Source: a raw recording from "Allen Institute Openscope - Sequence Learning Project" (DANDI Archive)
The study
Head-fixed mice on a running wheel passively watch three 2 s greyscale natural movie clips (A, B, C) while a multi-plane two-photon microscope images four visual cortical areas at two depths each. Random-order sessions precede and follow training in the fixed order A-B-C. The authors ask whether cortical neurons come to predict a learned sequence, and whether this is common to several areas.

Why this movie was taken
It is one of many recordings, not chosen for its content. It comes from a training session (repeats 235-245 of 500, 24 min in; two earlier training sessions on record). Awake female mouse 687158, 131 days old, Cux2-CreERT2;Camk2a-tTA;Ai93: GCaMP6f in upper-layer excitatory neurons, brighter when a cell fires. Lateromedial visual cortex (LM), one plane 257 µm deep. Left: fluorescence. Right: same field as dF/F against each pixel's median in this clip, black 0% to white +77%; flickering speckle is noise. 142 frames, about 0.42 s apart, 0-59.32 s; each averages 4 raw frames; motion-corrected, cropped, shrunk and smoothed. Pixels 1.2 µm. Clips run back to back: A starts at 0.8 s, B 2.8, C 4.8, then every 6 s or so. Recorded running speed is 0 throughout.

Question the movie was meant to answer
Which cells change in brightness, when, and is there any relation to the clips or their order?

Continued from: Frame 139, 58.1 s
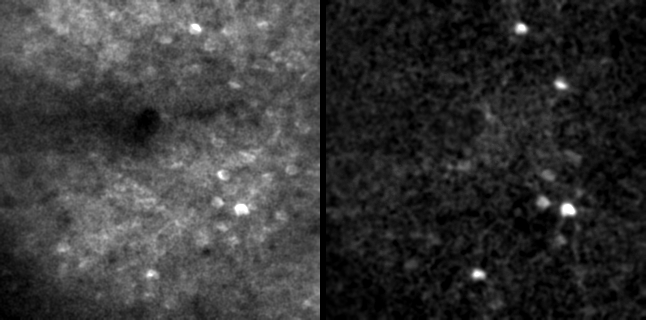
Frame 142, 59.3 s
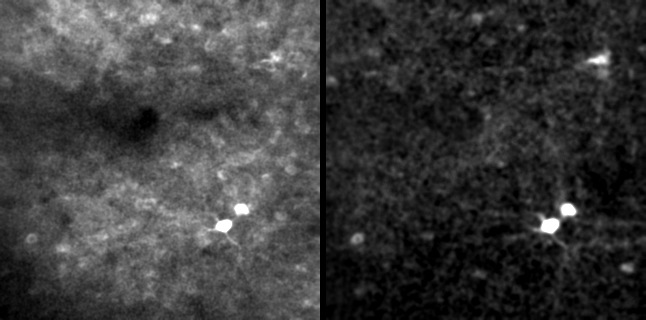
Firing passes from the mixed late-B group to two close neighbours as C begins (58.9 s), while the wider network stays sparse. The intense B neuron remains bright through 59.3 s, probably from continued spiking, although its signal exceeds the display limit and could hide some decay. Its weaker neighbour is nearly gone by 58.5 s. The two cells across the vessel and the deep soma fade by 58.9 s, as calcium clearance predicts.

A different neighbour, not raised at 58.5 s, is moderate at 58.9 s and intense by 59.3 s, with proximal dendrites lit, probably by back-propagating spikes. It also burst in the first second of C at 29.4 and 41.7 s, which favours a C response, though it has fired in A as well. A ring-shaped soma that brightens by 59.3 s is the edge cell of the C pair, now raised in its fourth C clip. Field-wide fluorescence climbs by about a tenth through B, with no step at C's onset.

Across about ten repeats, many cells fire preferentially at one moment of the sequence. The clearest is active in B in most of the later repeats, and others favour C or A. None responds every time, and firing just before C cannot be told from a response to the end of B. Separating clip tuning from learned order needs the random-order sessions.

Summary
Excitatory neurons in this LM plane fire sparsely and in brief bouts; calcium entering with spikes brightens GCaMP6f, which dims over about a second as calcium is cleared. At most moments a few somata are active, and the set turns over within one or two samples. Strong bursts also light proximal dendrites, probably through back-propagating spikes (42.9, 59.3 s). Some neurons fire again after dimming, so their bouts cross clip boundaries (41.7-42.9, 50.9-52.2 s).

Population activity varies too. The plane is nearly silent at 27.3 s and in mid-B at 33.7 s, broadly active at C's onset at 29.0 s, where brain movement may contribute, and recruits a cluster late in B at 51.3-52.2 s that subsides around C's onset. Shared visual input, recurrent excitation and arousal could all shape these episodes; running, recorded as zero, does not explain them.

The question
The movie shows which cells brighten and when, and there is a relation to the clips. The pattern of active cells resembles itself most one and two full A-B-C repeats later (6 and 12 s), and about a quarter of active sites favour one moment of the sequence where one in twenty is expected by chance. Other cycle lengths show no such excess, nor does a random-order recording from the same mouse, though in another area. One cell fires in B at 39.5, 45.9, 51.7 and 57.6 s. A pair fires in C at about 36, 41 and 54 s. One cell fires at A's onset at 0.8, 6.7, 13.0 and 24.8 s, although it also fires once in B. Another fires around C's onset at 4.6, 10.9 and 16.8 s; later its site is active in mid-to-late A (44.2, 56.4 s). No cell responds in every repeat, as in V1, where responses to a repeated natural movie are brief episodes, precise in time but variable in gain (PMC8397750).

Anticipation is not shown. One deep soma fires 0.2-0.3 s before C at 28.6, 46.7 (weakly) and 52.6 s, but this is equally a response to the end of B, and broad late-B activity (34.5, 52.2 s) was missing at 46.7 s. Ten repeats, all in one order, cannot separate clip tuning from sequence learning. The set of locked cells also differs between the two halves, as the resting image changes slightly, so focal drift may hide or reveal cells.

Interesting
1. A field-edge dendritic arbor flashed at 34.5, 42.1, 46.3 and 47.5 s with no soma seen: twice late in B, and at 1.2 and 0.6 s into C, never in A. This could be back-propagating spikes or dendritic calcium spikes. I am sure of the flashes, fairly sure that it is one arbor, and unsure of any timing preference. Volumetric imaging with somatic recording, over many repeats, would test this.

2. Neuropil and somatic activity fell together near 27.3 s, then rose at 29.0 s. Field-wide fluorescence also tends to be lowest around the A-to-B change and to climb through B, which would fit shared visual drive; arousal could also change shared input without running. Confidence is low, because the locking is weak and focus shifts are plausible. Pupil and face video, compared with the simultaneously imaged planes and a calcium-insensitive fluorophore, could separate these.

3. Close neighbours sometimes fired in overlapping or successive bouts (51.3-53.0, 58.1-59.3 s), which might reflect local coupling or common input. I am confident of the overlap, not of a mechanism; the 4.6 s pair did not recur together. Distance-dependent correlations after neuropil correction, then single-cell photostimulation, would test it.

